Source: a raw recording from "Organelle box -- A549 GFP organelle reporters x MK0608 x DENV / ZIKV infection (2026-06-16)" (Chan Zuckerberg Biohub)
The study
Live A549 human lung adenocarcinoma cells carrying one GFP organelle marker and one mCherry virus reporter are imaged with or without dengue or Zika virus, and with MK-0608 (an inhibitor of viral genome replication) or its solvent DMSO.

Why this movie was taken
It is the uninfected, DMSO (vehicle) control, well A5, the only field listed for this condition with this marker; the other conditions are uninfected with MK-0608, and Zika with DMSO or MK-0608. Top left: GFP-TOMM20 (mitochondrial outer membrane), a maximum projection that may not span the cells' whole depth. Top right: label-free phase, one plane. Bottom left: mCherry pAL17, a Zika translocation sensor; from general knowledge, such sensors are anchored in the endoplasmic reticulum and move into the nucleus once cut by the viral protease. Bottom right: merge, GFP green, mCherry magenta. Spinning-disk confocal, 0.353 µm per pixel; gamma 0.7, fixed contrast, bright parts can saturate. Four frames, at 0, 6, 12 and 18 h after the first; out-of-focus frames are black (listed as "2", unclear whether a frame number or a count). Cells can move, divide or detach unseen between frames. No bleaching, drift or focus correction.

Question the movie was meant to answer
Without virus or drug, how do the mitochondria, the sensor's distribution and the cell layer look over 18 h, as a baseline for the other wells?

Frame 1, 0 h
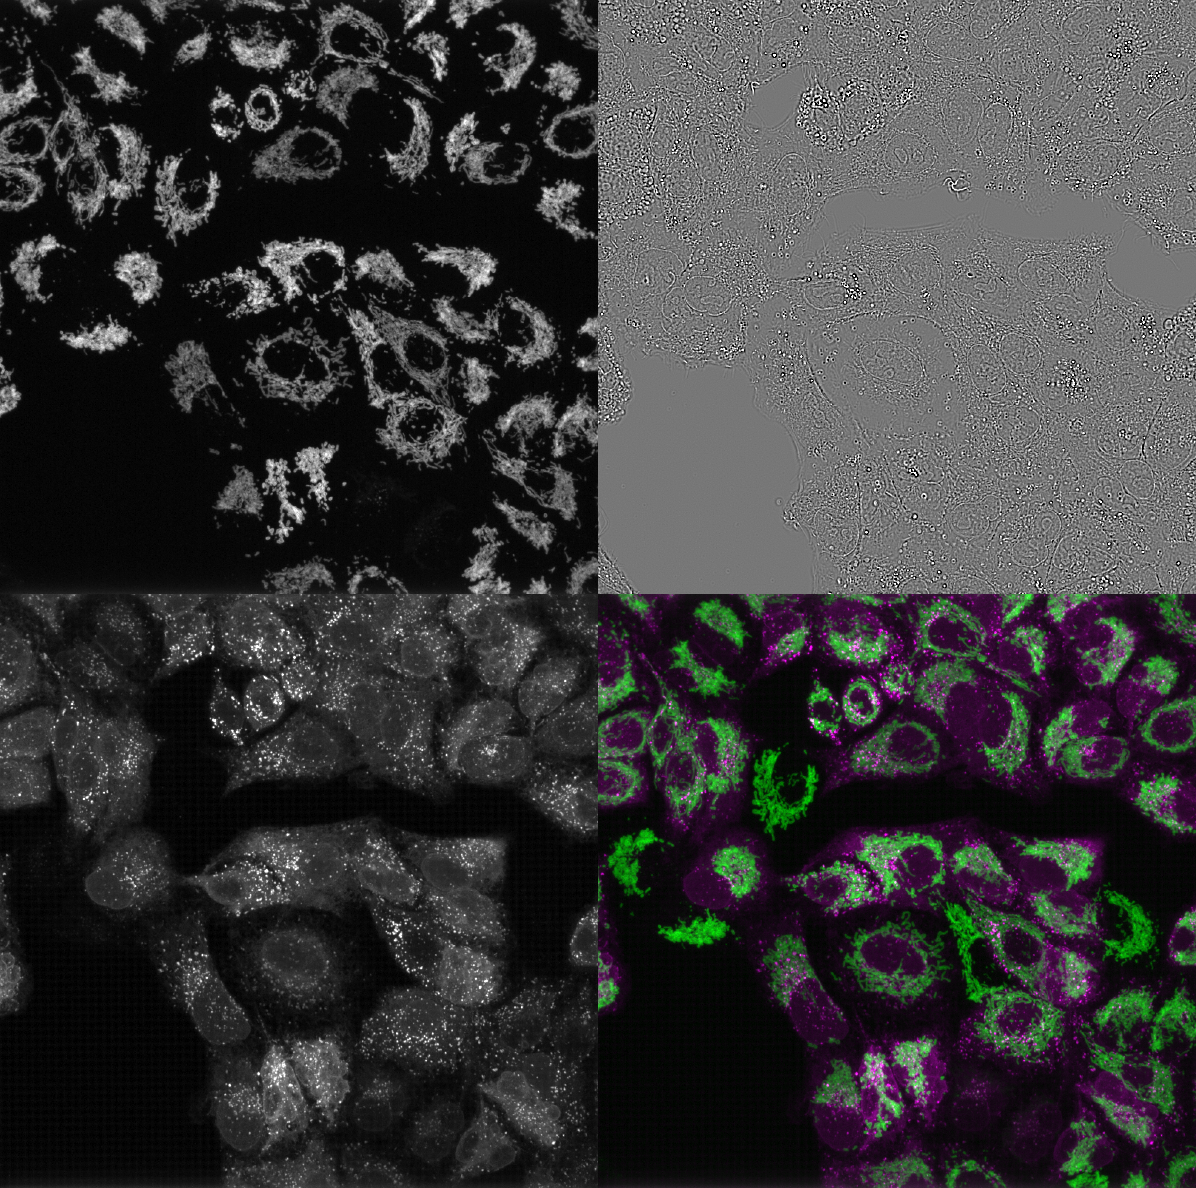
These A549 cells are growing as an incomplete epithelial sheet, and this uninfected, vehicle-treated well shows what they do with neither virus nor drug. TOMM20-GFP marks the outer membrane of the mitochondria, which make ATP and continually fuse, divide and move along microtubules. The sensor should stay anchored in the ER until the Zika protease cuts it and frees mCherry to enter the nucleus, so no virus-driven shift is expected here.

At the start, most cells are flat and spread, with nuclei and nucleoli visible in phase and thin margins bordering cell-free gaps that take up about 16% of the field. Their mitochondria are dense around the nucleus, often as a crescent on one side; a very large, flat cell spreads separate tubules around its nucleus. Two small, compact cells near a gap have mitochondria packed into rings beside coarse phase granules, so they may be stressed, rounding up or newly divided.

The sensor is diffuse with many bright puncta, perhaps lysosomes or aggregates, since mCherry stays fluorescent in lysosomes (PMC3931630). Nuclei are not empty of it: in the six measured, the signal is about 0.6 to 1.1 times that of the cytoplasm around them. The large cell's nucleus, at about 0.8, outshines only its thin outer cytoplasm, where there is little cell depth. Faint nuclear mCherry therefore cannot prove infection; only a clear nuclear excess could. Expression also varies: some cells carry TOMM20-GFP with almost no sensor, so they cannot report protease activity.

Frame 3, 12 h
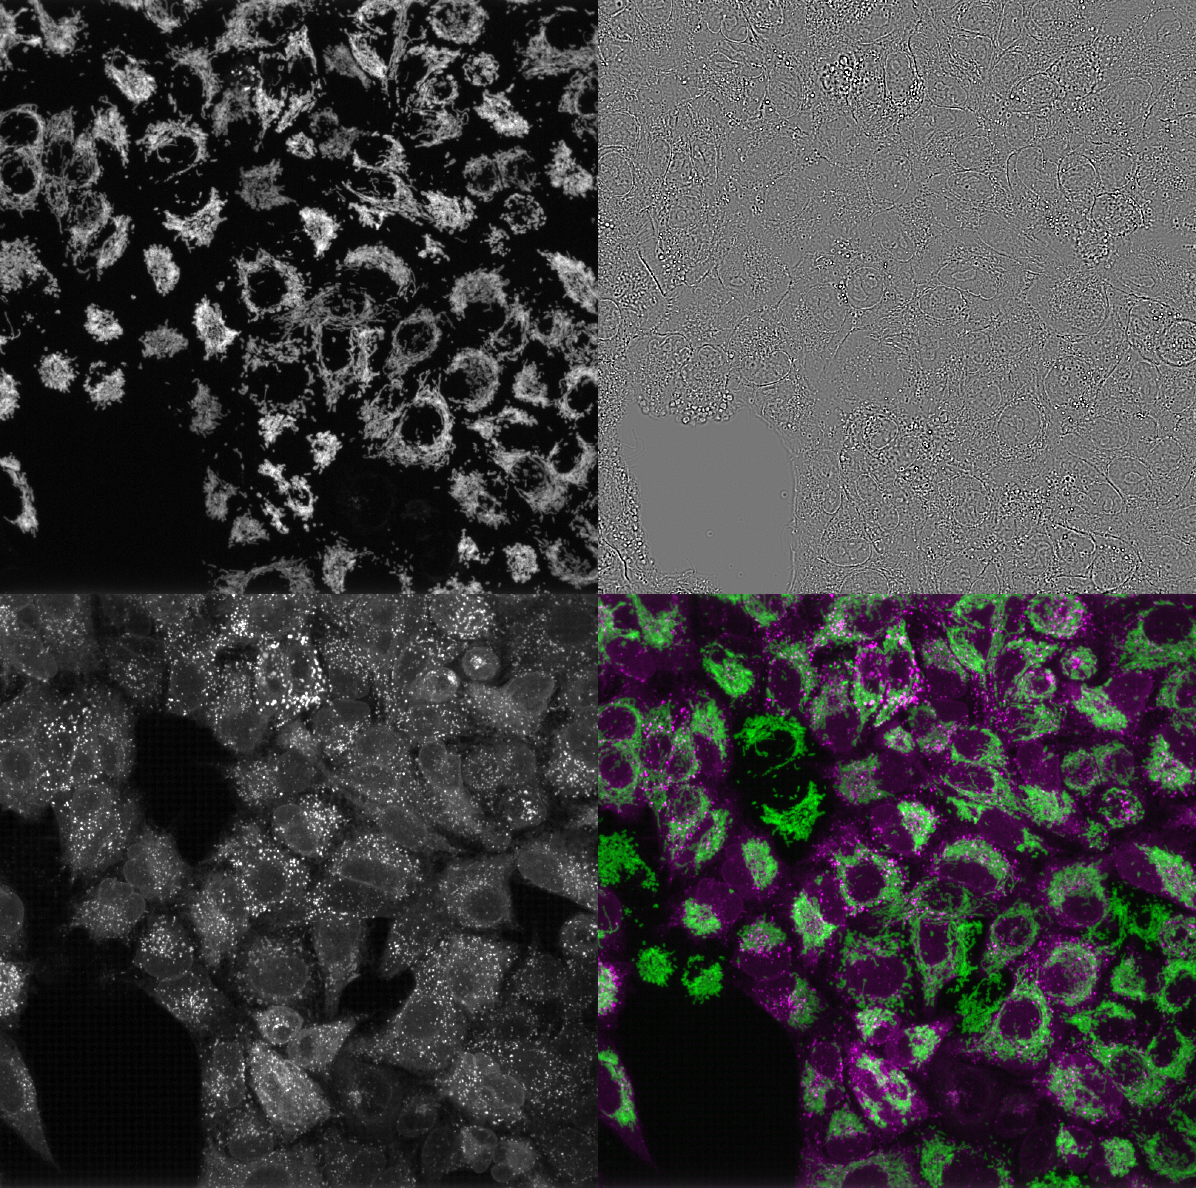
The sheet has become more continuous and crowded: cells now fill the central and right-hand gaps, and the large lower gap has shrunk from about 4,800 to 2,900 µm² as cells extend along its upper and left sides. Cell-free space fell from about 16% to 7% of the field. Spreading and migration into free space probably combine with proliferation, since the area holding TOMM20 rose by about a third while covered area rose by only about a tenth, with more, often smaller cells; cells moving in from outside the field could also contribute. No division was caught. Two sensor-negative cells, each with its own nucleus and mitochondria, now sit where one was near the former central gap, perhaps its daughters. Dark areas in the sensor there are cells lacking reporter, not holes.

Mitochondria remain largely tubular, in perinuclear crescents and rings, with no general fragmentation despite crowding. A few small, rounded cells have short or punctate mitochondria; some lie in neighbouring pairs, so they could be recent daughters or stressed cells, and either arises without virus.

The sensor remains diffuse and punctate, with no layer-wide nuclear shift. The two earlier compact cells are no longer recognisable. Two adjacent nuclei among unusually bright puncta lie nearby, so the pair may have spread out, but a clump of coarse granules with blurred TOMM20 spots beside them means that one cell may instead have died or detached.

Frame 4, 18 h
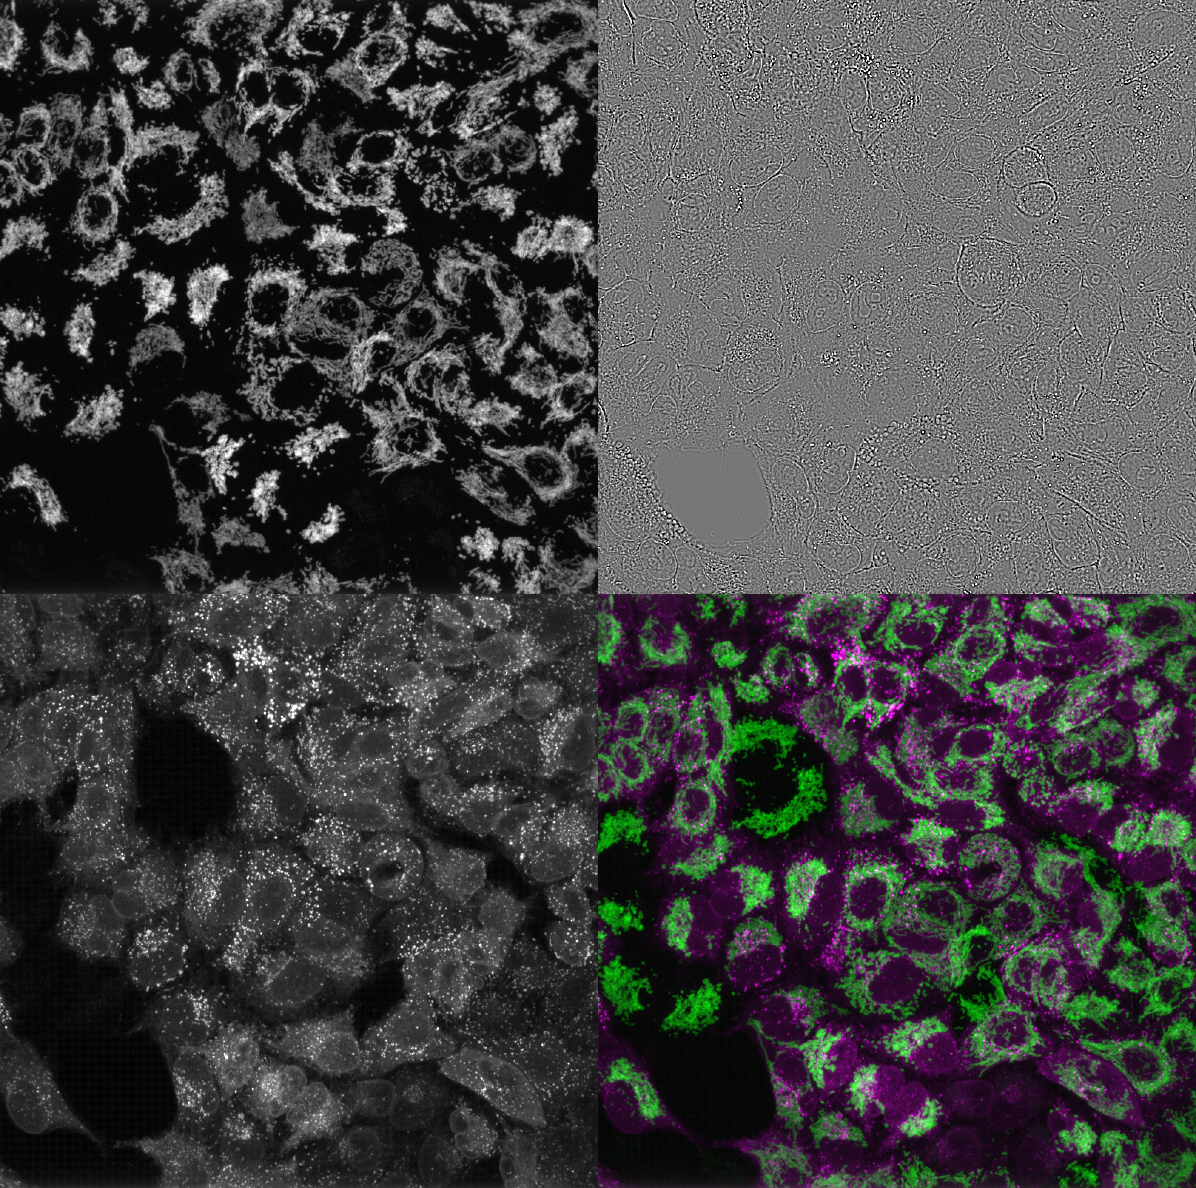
The sheet keeps sealing itself: the lower gap has lost about two thirds of its area since 12 h, falling to about 940 µm², and cells now bridge its lower side, so it is enclosed. Bordering cells probably crawl in on actin-driven lamellipodia. One stretches a thin process along the margin with mitochondria strung out inside, as expected for transport along microtubules. Sensor-negative cells have also filled in above the gap, so dark sensor areas still overstate the open space.

A rounded central cell, about 23 µm across, shows no nuclear outline in phase; its mitochondria are displaced from a middle zone where the sensor shows a dark bar about 12 µm long. It is probably in mitosis, the bar being condensed chromosomes. Not far away, two round bodies about 14 to 16 µm across press against each other, each with scattered, punctate mitochondria. They are probably sister cells that have just separated or are finishing cytokinesis, because mitochondria are cut into fragments during mitosis (PMC8595210); two stressed neighbours are the alternative. Together these support proliferation, though no cell was followed through division. At the former central gap, the two sensor-negative nuclei are now pressed together with a boundary line between them.

Elsewhere mitochondria range from long tubules to short, grainy clusters, and the sensor shows no layer-wide nuclear shift. The uninfected baseline is therefore a crowding, largely healthy layer with marked cell-to-cell variation.

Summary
A549 cells form an epithelial sheet that fills free space by spreading, migrating and probably dividing, while each cell keeps its own mitochondrial network. At 0 h the sheet was incomplete (about 16% cell-free), most mitochondria were perinuclear crescents, rings or tubules, and the sensor was diffuse with bright puncta. By 12 h cells had filled the central and right-hand gaps and the layer was more crowded. By 18 h bordering cells had enclosed the lower gap and taken about 80% of its original area in view, leaving about 2% of the field open. Two sights at 18 h are the best evidence for division: the rounded central cell with a sensor-free bar and displaced mitochondria, and two small round bodies pressed together with punctate mitochondria, probably new sisters. No cell was followed through division.

The sensor-negative site near the central gap also fits division: one nucleus is seen at 0 h, and two at 12 and 18 h. A boundary line between them at 18 h favours two cells over one binucleate cell, without proving it. Mitochondria stayed varied but showed no layer-wide fragmentation or collapse, and the sensor no layer-wide nuclear shift.

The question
The movie answers it for most purposes. The 0, 12 and 18 h frames agree on the baseline: a viable, increasingly confluent layer; perinuclear, mostly tubular mitochondria with some short or punctate ones; and a diffuse, punctate sensor. Nuclei measured across the three frames carried about 0.6 to 1.1 times the sensor signal of their surrounding cytoplasm. Crowding, rounding, puncta and faint nuclear mCherry therefore need neither virus nor drug. A strong nuclear excess is different: in a Zika and vehicle field at 18 h, selected clearly positive nuclei were about 3 to 7 times brighter than their cytoplasm, which no measured nucleus here approached. TOMM20 also became slightly more broken up over 18 h in that Zika field, but not here. Infected wells should still be compared as whole distributions and at matched density. Limits are one field, a black 6 h frame, intervals too long to follow cells, and no nuclear marker or cleavage control. Vehicle effects cannot be judged without untreated cells.

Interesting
1. Faint nuclear sensor signal without virus. Some reporter may be cleaved by host proteases, made without its anchor, or lie above or below the nucleus. In a similar ER-anchored reporter, nuclear translocation was not observed in uninfected cells (PMC9640912), whereas plain mCherry can enter HeLa nuclei (PMC13399571). The signal is fairly clear, the cause unknown. Test: confocal stacks with a nuclear dye, a mCherry western blot and an uncleavable sensor.

2. The two compact cells of 0 h may have been new daughters, not stressed cells. At 12 and 18 h two adjacent nuclei, framed by mitochondria at 18 h, lie nearby among unusually bright sensor puncta, which could be inherited lysosomes. A phase line between the nuclei at 18 h favours two cells over one binucleate cell, but a clump of coarse granules at 12 h could mean that one compact cell died. Confidence is low. Test: image every 10 minutes with histone, membrane and LysoTracker labels.

3. The lower gap's margin is smooth and concave in places at 12 and 18 h. A contractile actin cable might help close it alongside the crawling I suggested: in other epithelia, crawling acts at convex edges and purse-string closure at concave ones (PMC12527913), and cables make gaps rounder and smoother (PMC4510701). Confidence is low, because crowding could also smooth the edge. Test: label actin and myosin, and compare myosin with Arp2/3 inhibition.

